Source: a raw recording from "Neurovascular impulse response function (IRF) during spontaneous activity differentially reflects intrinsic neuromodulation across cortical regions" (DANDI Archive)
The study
The authors use widefield imaging of dorsal cortex in awake, head-fixed mice to ask how spontaneous neuronal activity, blood changes and the neuromodulators norepinephrine and acetylcholine are related. Pupil, whisking and body movement track arousal.

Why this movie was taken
It is one of many resting-state recordings, not chosen for its content; no stimulus is given. Female Thy1-jRGECO1a mouse Thy1_153, windows over both hemispheres, anterior up (possibly rotated or mirrored). Left: population neuronal calcium (jRGECO1a). Middle: acetylcholine (GRAB-ACh). Right: total haemoglobin (blood volume, from reflectance). All show the same field as change from each pixel's clip median; brighter is more. Black to white: calcium -7.2 to +10.8% dF/F, GRAB -4.0 to +4.6% dF/F, haemoglobin -3.8 to +4.5 uM. Single cells are not resolved. The clip is a 54 s excerpt, 0.3 s per frame; every second middle and right frame is interpolated. Fluorescence was corrected for haemoglobin absorption, but vessel artefacts can remain; motion and bleaching were not corrected. Pupil is 25-31% of eye diameter (recording median 35); whisking and movement stay near their medians, except movement in the last 2 s (3.9 against 2.3 mV). No scale bar.

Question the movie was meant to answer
How do spontaneous calcium, acetylcholine and blood volume vary over the cortex and time, and do they vary together?

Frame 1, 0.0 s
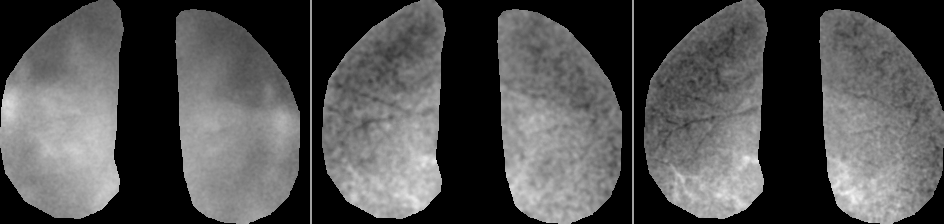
The dorsal cortex of this awake mouse is in a quiet, low-arousal state: the pupil is below its recording median, and whisking and movement are near theirs. Thy1-driven jRGECO1a reports pooled calcium in excitatory neurons, mainly pyramidal cells and their processes. GRAB-ACh reports acetylcholine, released in cortex largely by basal forebrain axons, and haemoglobin reports how much blood the vessels hold. In other work, local activity dilates arterioles and blood volume follows about a second or more later, while neuromodulators can also shift neuronal activity and vessel tone. With no stimulus, the recording tests how far these three spontaneous rhythms share places and timing.

At this moment neurons are moderately active across middle and posterior cortex and quieter frontally. Matching lateral foci, probably in somatosensory cortex, are the most active in both hemispheres, a symmetry that fits callosal coupling or shared thalamic input. Blood volume is raised posteriorly, especially along branching posteromedial vessels, and low anteriorly. Acetylcholine shows a similar gradient, but vessel outlines in its map suggest that residual haemoglobin absorption contributes. The lateral calcium foci have no clear blood counterpart, perhaps because the vascular response lags; one frame cannot show that.

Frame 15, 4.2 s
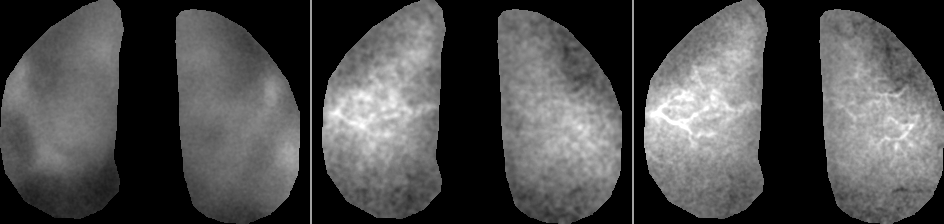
Neurons fire a bilateral burst, and the local vessels then fill with blood. Pyramidal populations are quiet posteriorly at 0.6 s, become active in matching lateral cortex by about 2.1 s, recruit more medial, probably somatosensory, cortex by 2.7 s, and peak there at 3.3 s, most strongly in one hemisphere. Calcium has largely fallen by 4.2 s, lowest posteriorly. The mirrored timing again favours callosal or shared thalamic drive.

Blood volume is nearly flat until 3.0 s, then rises in the same middle and lateral territory at 3.6 s and more at 4.2 s, roughly 1 s behind the burst, and most in the more active hemisphere. The filling trees root laterally, so they are probably dilating branches of the middle cerebral artery. This supports the lag proposed earlier, while the initial posterior blood excess has drained.

Acetylcholine appears modestly raised at 2.7 s, before the blood rises, suggesting some release with the burst. Its later increase carries the vessel pattern, so part is probably residual haemoglobin absorption.

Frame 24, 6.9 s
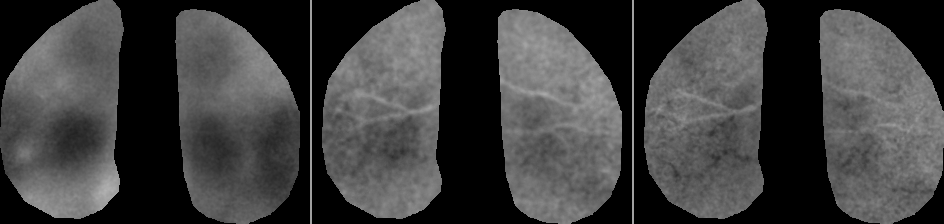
The cortex shifts from one broad burst to brief, local ones, while the blood that filled the earlier territory drains away. Pyramidal populations fire in mirrored anterolateral patches at 4.5 s and laterally in both hemispheres at 4.8 s, then at a posterolateral focus mainly in one hemisphere at 5.1 s, and in mirrored frontal, probably motor, patches at 5.4 s. By 6.3 to 6.6 s calcium is low across posterior cortex while anterolateral populations fire, longest in one hemisphere; at 6.9 s paired medial patches remain quiet while one hemisphere's posterior edge becomes active. Such fast changes fit shifting synaptic drive better than one steady wave.

Blood volume smooths over these bursts. One lateral arterial tree fades steadily while its counterpart stays full until about 6.0 s. Anterolateral blood rises by 5.4 s in one hemisphere, about 0.9 s after its neurons fired; the frontal burst has no clear blood response by 6.9 s. Lines running to the midline remain, probably veins, which empty later than arterioles.

GRAB-ACh jumps across both hemispheres at 6.0 s without a matching blood rise, then falls by 6.6 s: possibly brief, diffuse acetylcholine release, but a single-sample artefact remains possible.

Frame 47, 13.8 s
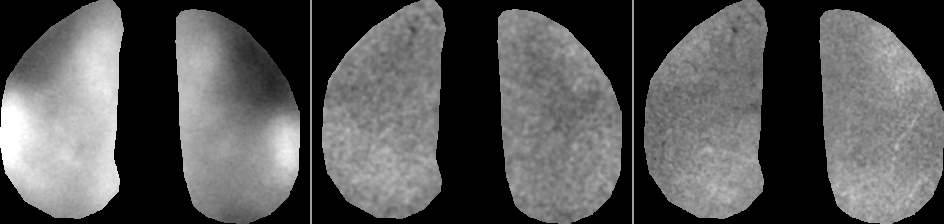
Pyramidal populations return to broad, synchronous bursting after quieter moments, and the blood goes through a trough and a refill. Calcium is low over most cortex at 8.4 s, then posterior and posterolateral cortex fires strongly on both sides at 8.7 s, more in one hemisphere, and falls deeply again by 9.6 s. After another quiet stretch, most of both hemispheres rises at 11.4 s. Frontal and middle cortex then falls low at 12.6 s before the strongest burst yet at 13.8 s, in lateral somatosensory and medial frontal territories. Anterolateral cortex stays low on both sides, so the drive is bilateral but selective.

Vessel trees lose blood between 6.9 and 9.0 s and are emptiest again at 10.8 s, probably as arterioles narrow after the earlier activity faded; the 8.7 s posterior burst brings no filling there. Blood is already recovering by 11.4 s, so the rise then cannot have started it, but middle cortex alone gains a further 1.5 uM by 12.6 s, about 1.2 s later, again fitting a local vascular lag. Blood is nearly flat during the new burst. The midline-directed lines darken later than the tissue around them, as veins should.

GRAB-ACh dips with dark vessel outlines at 9.3 s, so much of that fall may be residual absorption. It shows no matching surge at 13.8 s.

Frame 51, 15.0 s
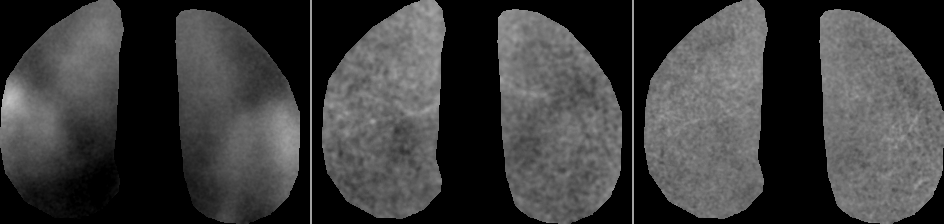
Pyramidal populations end the strongest burst almost at once. Between 13.8 and 14.1 s calcium falls over both hemispheres, most at the lateral foci, which become quieter than neighbouring cortex. A drop this abrupt implies that firing stopped in synchrony, probably through loss of shared drive or inhibition, as in the silent phase of a slow rhythm. Activity then returns piecemeal: a posterolateral focus mainly in one hemisphere at 14.4 s, little at 14.7 s, then paired lateral, probably somatosensory, foci at 15.0 s. Posteromedial cortex meanwhile falls silent, more deeply in one hemisphere.

Blood volume rises modestly over both hemispheres at 14.4 s, 0.6 s after the burst, by about 0.7 uM on average and most in lateral cortex, and is back at its median by 15.0 s. This fits a small, short dilation matching so brief a burst, but it rests on one true sample. A lateral vessel tree that was full also fades by 15.0 s.

GRAB-ACh rises at 14.4 s and falls by 15.0 s together with the blood, in posteromedial patches too. Most of this change is therefore probably residual absorption, and acetylcholine need not have changed.

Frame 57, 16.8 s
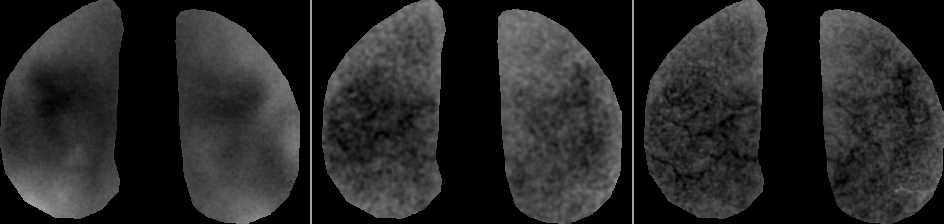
Vessels lose blood across both hemispheres while pyramidal populations fire only in weak, shifting patches. Blood volume declines steadily, and by 16.8 s it is about 2 uM below its median and branching trees in middle and posterior cortex stand out as depleted, probably because arterioles are narrowing. No later filling follows the short rise after the 13.8 s burst; the emptying may instead follow the lull in firing, though noradrenergic constriction, unmeasured here, is another possibility.

The paired lateral calcium foci go quiet by 15.6 s and stay low until 16.2 s. Posterior, probably visual, cortex alternates faster: silent at 15.3 s, recovered by 15.9 s, silent again by 16.2 to 16.5 s, then active along its edge at 16.8 s as middle cortex quiets. This fits slow alternation between active and silent states, about a second per cycle, which blood does not track.

GRAB-ACh rises at 15.6 s, most in medial frontal cortex, without a matching blood rise, suggesting brief acetylcholine release. Its later fall copies the emptying vessels, so residual absorption probably contributes.

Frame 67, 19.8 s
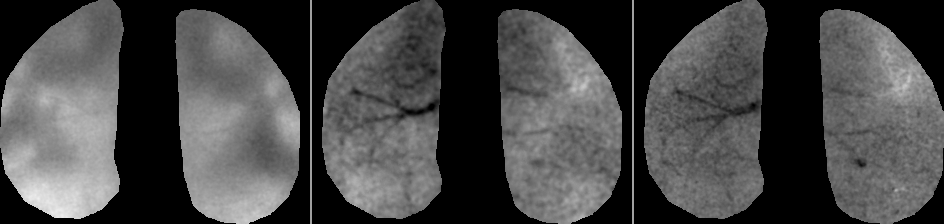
Pyramidal populations now alternate activity between anterolateral and posteromedial cortex, as blood volume reaches its trough and begins to recover. Paired lateral foci fire at 17.7 s and a strong bilateral anterolateral burst follows at 18.3 s while posterior cortex is silent. Middle cortex leads at 18.9 s, activity flips back anterolaterally by 19.2 s with added posterolateral foci, and from 19.5 to 19.8 s medial and posterior cortex is active. Such reversals suggest antiphase networks, possibly through alternating shared drive, in mirrored territories.

Blood is lowest at 17.4 s, about 2.8 uM below its median, and recovers about half of that by 18.3 s, before it could answer the burst then. Lateral cortex refills furthest by 18.6 s, about 0.9 s after its foci fired, fitting neurovascular lag; slow vasomotion or a neuromodulator may drive the wider recovery. Anterolateral blood also climbs to 19.8 s, about 1.5 s after the burst there, clearly in one hemisphere and weakly in the other. A midline-converging tree stays depleted as tissue refills, as expected of draining veins.

GRAB-ACh follows the blood trough, the dark tree and the anterolateral patch, so residual absorption probably dominates; acetylcholine release cannot be inferred.

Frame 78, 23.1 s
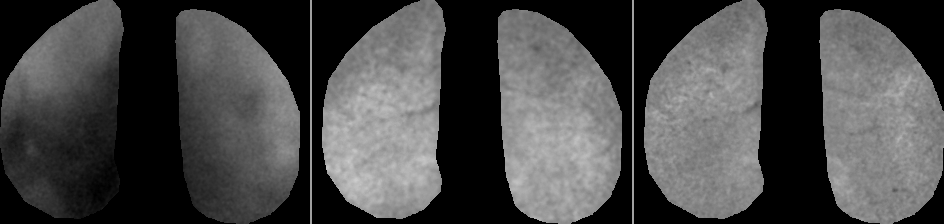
Pyramidal populations build from regional exchange to a nearly cortex-wide burst, then fall silent together. Anterolateral cortex is quiet on both sides at 21.0 s while middle and posterior cortex fires. After a lull at 21.6 s, lateral foci return at 21.9 s and most of both hemispheres is active at 22.5 s. By 23.1 s calcium has collapsed, deepest posteromedially in one hemisphere. This resembles the earlier burst and silence, suggesting widespread synaptic drive followed by its withdrawal or by inhibition.

Blood fills posteromedial vessels in both hemispheres by 21.0 s, about 1.2 s after posterior activity at 19.8 s, fitting neurovascular lag, then drains. The depleted midline-converging tree largely refills. New faint filling in middle and anterolateral cortex at 23.1 s may follow the 21.9 s foci; any response to the larger burst could still come.

GRAB-ACh is raised over middle and posterior cortex at 23.1 s while blood there is nearly flat, so acetylcholine release is plausible, though interpolation blurs its timing. Its 21.0 s rise shares the vessel pattern and is less secure.

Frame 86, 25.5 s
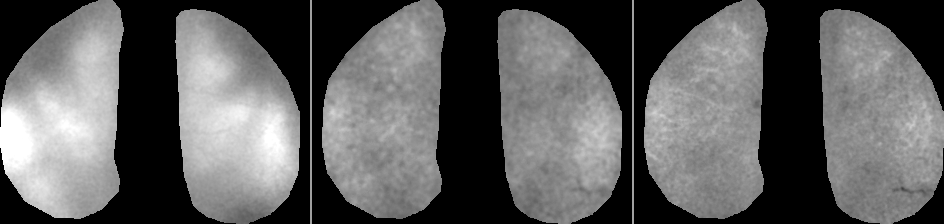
Pyramidal populations rebound from the shared silence within 0.3 s, then swap activity back and forth between posterior and frontolateral cortex. At 23.4 s both hemispheres fire, most strongly along the posterolateral edge of one. At 23.7 s posterior cortex drops while paired lateral and medial frontal foci stay active, at 24.0 s middle and posterior cortex fires again over a quiet frontal cortex, and at 24.3 s the mirrored lateral and frontal foci return. After a lull at 25.2 s, lateral, middle and medial frontal territories fire together at 25.5 s while anterolateral cortex stays low, much as at 13.8 s, suggesting the same network is recruited again.

The burst at 22.5 s is followed by modest filling of frontal, lateral and middle cortex, about 1 to 1.8 uM by 23.4 to 24.0 s, while posterior blood stays flat although posterior neurons also fired. Lateral vessels fill further by 25.2 s, about 0.9 s after the matching foci, again fitting neurovascular lag. One posterolateral vessel darkens sharply, through emptying or slight displacement.

GRAB-ACh shifts from posterior to lateral cortex by 24.6 s, before clear filling there, so local acetylcholine release is possible; by 25.2 s it shares the blood pattern and is less secure.

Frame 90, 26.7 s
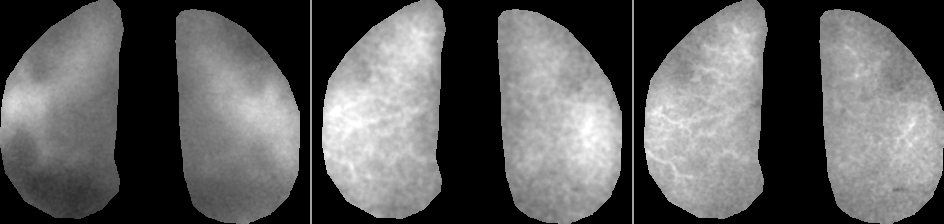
Pyramidal populations end the cortex-wide burst region by region, and blood follows it. Middle cortex drops by 25.8 s, while paired lateral foci and medial frontal patches keep firing. Posteromedial cortex falls silent at 26.1 s, activity partly rebounds at 26.4 s, and by 26.7 s posterior cortex is quiet again, leaving a mirrored lateral-to-frontal band active. Shared drive probably persists longest in that band, while posterior cortex alternates separately.

Lateral, middle and frontal vessels fill between 25.8 and 26.7 s, about 1 s after the burst. Filled branches root laterally, fitting dilating arterioles, and anterolateral cortex, quiet during the burst, stays low in blood. Earlier activity at 24.3 s may contribute to the filling. The darkened posterolateral vessel is recovering.

GRAB-ACh rises broadly by 26.4 s. Vessel branches in its map point to residual haemoglobin artefact, but its lateral patches are broader and smoother than the filling and were already raised at 25.8 s, so some local acetylcholine release is plausible.

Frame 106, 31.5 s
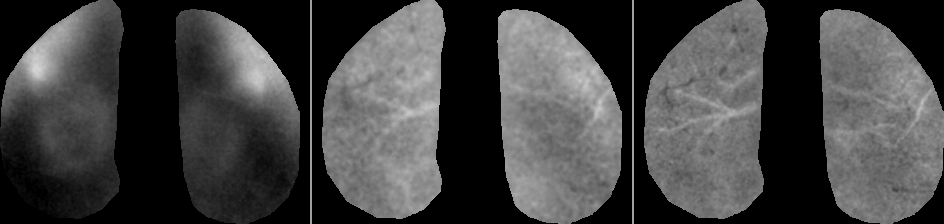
Pyramidal populations fire a run of bursts that moves from anterolateral to middle and posterior cortex, and the blood response follows the same path, the largest so far. At 27.0 s anterolateral, lateral and frontal populations of both hemispheres fire strongly. Calcium then shifts and peaks at 28.2 s in middle and posteromedial cortex, more strongly in one hemisphere, and collapses by 29.1 s, leaving only weak activity in middle cortex. Withdrawal of shared drive or inhibition could end it. Activity returns along the lateral edges at 30.0 s and in mirrored anterolateral territories by 30.6 to 31.5 s, while posterior cortex falls silent, renewing the antiphase pattern.

Anterolateral blood rises about 2 uM on both sides by 28.2 s, 1.2 s after its neurons, then middle and posterior cortex fills 2 to 3 uM by 29.4 s, again 1.2 s behind and most in the more active hemisphere. This match supports neurovascular coupling. Tissue drains by 31.5 s while the midline-converging tree stays full, supporting a venous identity. The later anterolateral activity has no broad blood response yet.

GRAB-ACh falls between 27.6 and 28.2 s as calcium peaks and without matching blood loss, so earlier acetylcholine release may be ending. Its later vessel trees are probably residual absorption.

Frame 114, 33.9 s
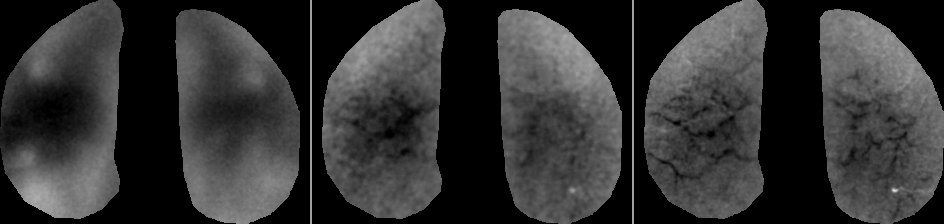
Blood volume now takes up the antiphase pattern that the neurons set about a second earlier. Anterolateral pyramidal populations keep firing to 31.8 s while middle and posterior cortex is nearly silent. Anterolateral blood then gains about 1 uM by 32.4 s and holds near or above its median, most in one hemisphere, as branches in middle and posterior cortex empty progressively to 33.9 s. This fits sustained dilation in one territory and loss of dilation in the other, though active constriction is possible. The midline-converging tree, full at first, empties last, again fitting veins.

Neurons meanwhile change faster. Most of both hemispheres fires at 32.4 s, paired anterolateral foci return at 33.0 s over a quiet posterior cortex, and by 33.9 s posterior cortex is active while middle cortex is silent. The brief 32.4 s activity does not stop the emptying.

At 31.8 s GRAB-ACh stays raised in anterolateral cortex as it falls elsewhere, before blood recovers there, and it climbs further by 32.4 s, so locally maintained acetylcholine release is plausible. Its later fall in middle cortex is deeper in one hemisphere although vessels empty in both, suggesting more than residual absorption; calcium is also lower there.

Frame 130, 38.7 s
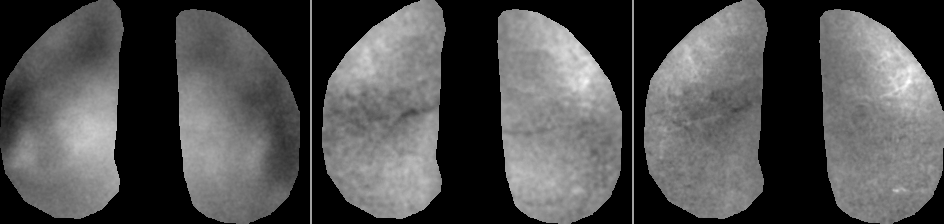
Anterolateral pyramidal populations fire long enough for blood to map their activity in both hemispheres. Middle cortex stays silent at 34.8 s while lateral edges and medial frontal patches fire, then most of both hemispheres is active by 35.4 s. By 36.3 s firing concentrates in mirrored anterolateral territories and persists there at 37.2 s over a nearly silent posterior cortex. The pattern inverts by 38.7 s, when middle and posteromedial populations lead, extending the antiphase exchange.

Middle-cortex vessels begin refilling by 34.8 s, before the 35.4 s burst, so that burst cannot explain all of it. Anterolateral trees fill by 37.2 s, gaining about 2 to 4 uM within 1.2 s of their neurons' onset, and most in the more active hemisphere, strong support for local neurovascular coupling. Middle vessels empty meanwhile, then recover by 38.7 s.

GRAB-ACh deepens in middle cortex at 34.8 s although blood is recovering, so acetylcholine probably falls there with calcium. Its anterolateral rise shares the vessel trees, but its posterior rise at 38.7 s exceeds the smaller blood recovery there, making release plausible.

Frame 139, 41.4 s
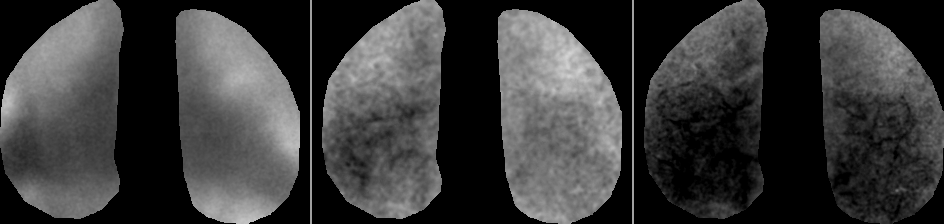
Acetylcholine surges in both hemispheres as the animal probably rouses slightly, and deep vascular emptying follows. GRAB-ACh peaks at 39.0 s, strongest posteromedially, and stays high through 40.2 s. Posterior blood is also refilling by about 1.6 uM at that moment, but GRAB-ACh rises 5% there and as much in middle cortex, where blood gains under 1 uM, so residual absorption explains only part. Whisking and movement tick up in this window and the pupil then reaches its widest of the clip (31%). In other work cortical acetylcholine tracks spontaneous pupil dilation and facial movement (PMC13251989), so basal forebrain release is the likeliest cause. The 38.7 s rise may be interpolation from this surge.

Pyramidal populations meanwhile go quiet, first frontally and laterally at 39.0 s, then nearly everywhere by 39.6 s. Mirrored anterolateral cortex fires at 40.2 s, most of both hemispheres is moderately active at 40.5 s, and a band along the anterolateral and lateral edges leads at 41.4 s while middle cortex is silent.

Middle and posterior branches empty from 40.2 s, deepest in one hemisphere. The shared silence could explain its start, but the brief 40.5 s rebound does not halt it, so unmeasured noradrenergic constriction may contribute. GRAB-ACh falls less than the emptying vessels would predict, so acetylcholine may stay raised to 41.4 s.

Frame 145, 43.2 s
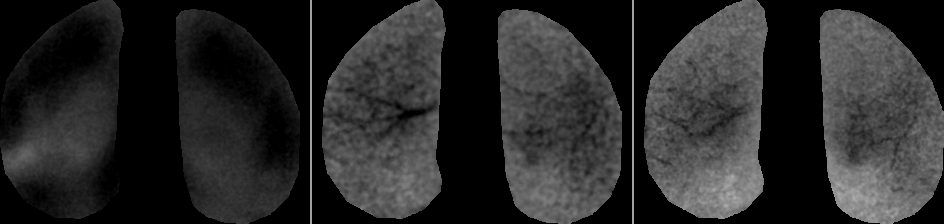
Pyramidal populations pass activity rapidly from front to back and then fall silent, as blood refills the emptied vessels. After a lull at 41.7 s, paired lateral foci and medial frontal patches fire at 42.0 s, the network seen before. Posterior cortex takes over at 42.3 s, strongest along one posterolateral edge, while anterolateral cortex is quiet. Middle cortex fires on both sides at 42.9 s, then calcium collapses almost everywhere by 43.2 s, leaving one weak lateral focus. Synchronous loss of drive or inhibition could cause this.

Blood recovers from about 41.7 s, too early to result from these bursts; the 40.5 s activity or fading constriction may contribute. Posterior cortex fills most by 43.2 s, about 0.9 s after its burst, fitting neurovascular lag. The midline-converging tree lags behind tissue, again like veins.

GRAB-ACh keeps falling frontally and across one hemisphere while blood recovers, so acetylcholine from the 39 s surge is probably clearing. The dark tree in its map remains likely residual absorption.

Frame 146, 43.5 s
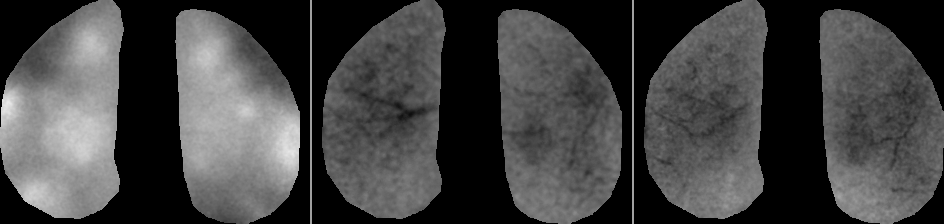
Pyramidal populations rebound from near-complete silence into a bilateral burst within one 0.3 s frame. Calcium rises together in paired lateral, probably somatosensory, foci, medial frontal patches and middle cortex, while anterolateral cortex stays comparatively low, so the network seen at 13.8, 25.5 and 42.0 s is recruited again. Lateral cortex in one hemisphere goes from among the quietest tissue to the most active; in the other, the new lateral and posterolateral foci flank the weak focus left at 43.2 s rather than growing from it. Near-simultaneous onset in separate territories favours shared thalamic or callosal drive, perhaps the active phase of a slow rhythm, over slow local spread.

Blood volume barely changes, as expected if vessels lag by about a second; middle-cortex branches remain depleted and the posterior filling eases slightly. GRAB-ACh shows no matching rise, so the burst has no visible acetylcholine surge at onset, though interpolation could blur a brief one. Its dark tree persists, probably as residual absorption.

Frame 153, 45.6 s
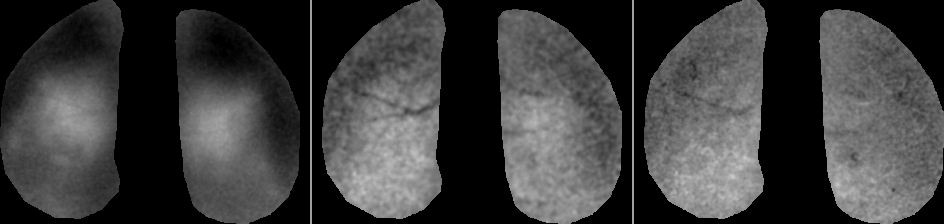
Pyramidal populations end the burst region by region and, after a near-complete silence, restart in posterior and middle cortex, where blood follows. Middle cortex drops first at 43.8 s, while paired lateral foci and medial frontal patches keep firing, as after the 25.5 s burst. Nearly all cortex is quiet at 44.1 to 44.4 s. Middle and posterior cortex of both hemispheres then fires strongly at 44.7 s and stays active at 45.0 s, while anterolateral and frontal cortex remains low. Activity concentrates along both posterior edges at 45.3 s, then retreats to mirrored middle patches at 45.6 s as frontal and lateral cortex falls silent.

Middle-cortex branches refill only partly by 44.1 s, probably too soon to answer the 43.5 s burst alone. One lateral edge fills at 44.4 s, about 0.9 s after its strong focus, fitting neurovascular lag. Posterior blood rises about 2 uM in both hemispheres by 45.6 s, about 0.9 s after the 44.7 s burst.

GRAB-ACh rises smoothly across middle and posterior cortex from 45.0 s in both hemispheres. In posterior cortex the rise matches the blood change and is probably largely residual absorption; in middle cortex it exceeds it, so acetylcholine release alongside the renewed firing is plausible there.

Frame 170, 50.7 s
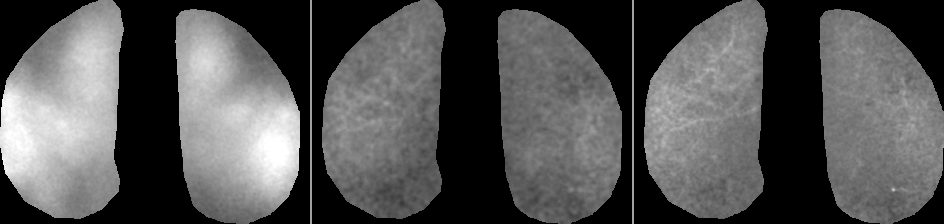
Pyramidal populations exchange activity between territories, fall almost silent together, then join in one of the largest bursts of the clip, while blood volume swaps from posterior to frontolateral cortex. Middle, lateral and posterior populations fire broadly at 45.9 s and middle cortex again at 46.8 s. Mirrored anterolateral populations then fire from 47.1 to 47.4 s over a silent posterior cortex, and lateral foci with frontal patches follow at 48.3 and 48.9 s. Middle and posterolateral cortex leads at 49.8 s. Nearly all cortex is quiet at 50.4 s, and by 50.7 s most of both hemispheres is active, strongest laterally, with anterolateral cortex again low. Such a switch within 0.3 s repeats the one at 43.5 s and suggests shared drive to the recurring network.

Posterior vessels are fullest at 46.2 s, about 1 to 1.5 s after posterior firing, then drain. Anterolateral blood rises about 2.5 uM in both hemispheres by 48.0 s, 0.9 s after its neurons, and lateral and middle trees fill in one hemisphere, so the blood inherits the swap. The midline-converging tree fills later still, fitting veins. Blood has not yet answered the new burst.

GRAB-ACh shares the posterior vessel filling at 46.2 s, so that part is insecure. It is low posteriorly by 50.7 s, somewhat more than blood, so acetylcholine may be low there; the burst shows no accompanying surge.

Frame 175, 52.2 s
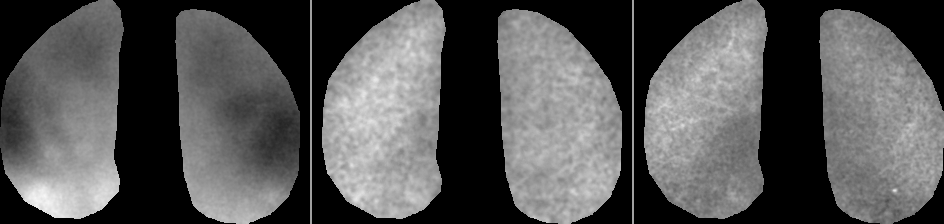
Acetylcholine probably surges across both hemispheres as pyramidal populations move from the burst into another front-to-back exchange. GRAB-ACh is lowest posteromedially at 51.6 s, then brightens almost everywhere by 52.2 s, by about 2% on average. Blood rises too, but only by about 0.8 uM, and the vessel lines in the GRAB map fade, so residual absorption explains only part. Movement rises in the last 2 s, so basal forebrain release with arousal is likely, although motion could contribute and only one true sample shows the jump.

Calcium collapses by 51.0 s, partly rebounds in paired lateral and medial frontal territories at 51.3 s, and narrows to anterolateral and lateral edges at 51.6 s over silent middle cortex. By 52.2 s the lateral edges fall silent and posterior cortex fires, strongest in one hemisphere, renewing the antiphase pattern.

Blood barely changes for 0.9 s after the burst and then rises slightly over both hemispheres at 52.2 s, remaining highest in lateral-to-frontal tissue of one hemisphere. So small and late a rise, coinciding with the GRAB-ACh jump, may reflect the burst or the arousal change; coupling to this burst is weak at best.

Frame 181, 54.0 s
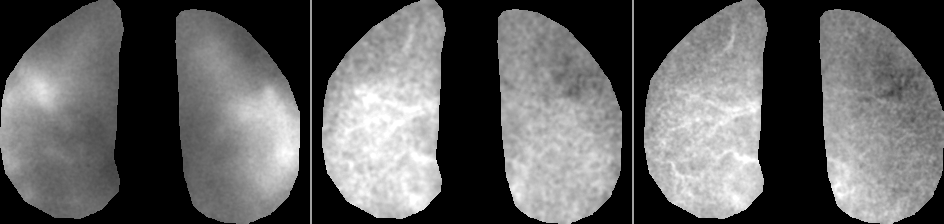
Pyramidal populations build another large burst over middle and posterior cortex, and blood follows. Posterior firing fades by 52.5 s, then one hemisphere's lateral edge fires at 52.8 s and most of that hemisphere by 53.1 s, before the other. By 53.4 s both fire behind silent anterolateral cortex. Calcium collapses at 53.7 s, and lateral foci restart on both sides at 54.0 s, so the antiphase exchange continues.

Posterior vessels fill from about 53.4 s, roughly 1.2 s after posterior firing. By 54.0 s middle and posterior trees are full, most in the hemisphere that led, while the other's anterolateral cortex empties. This fits lagged, local coupling. The midline-converging tree brightens with the tissue, sooner than its usual venous lag, perhaps because this filling is fast or because the animal is moving.

GRAB-ACh remains moderately raised at 52.8 s, making a single-sample artefact less likely, then falls anterolaterally by 53.4 s while blood is nearly flat, so acetylcholine is probably clearing there. Its final vessel-patterned rise is largely residual absorption.

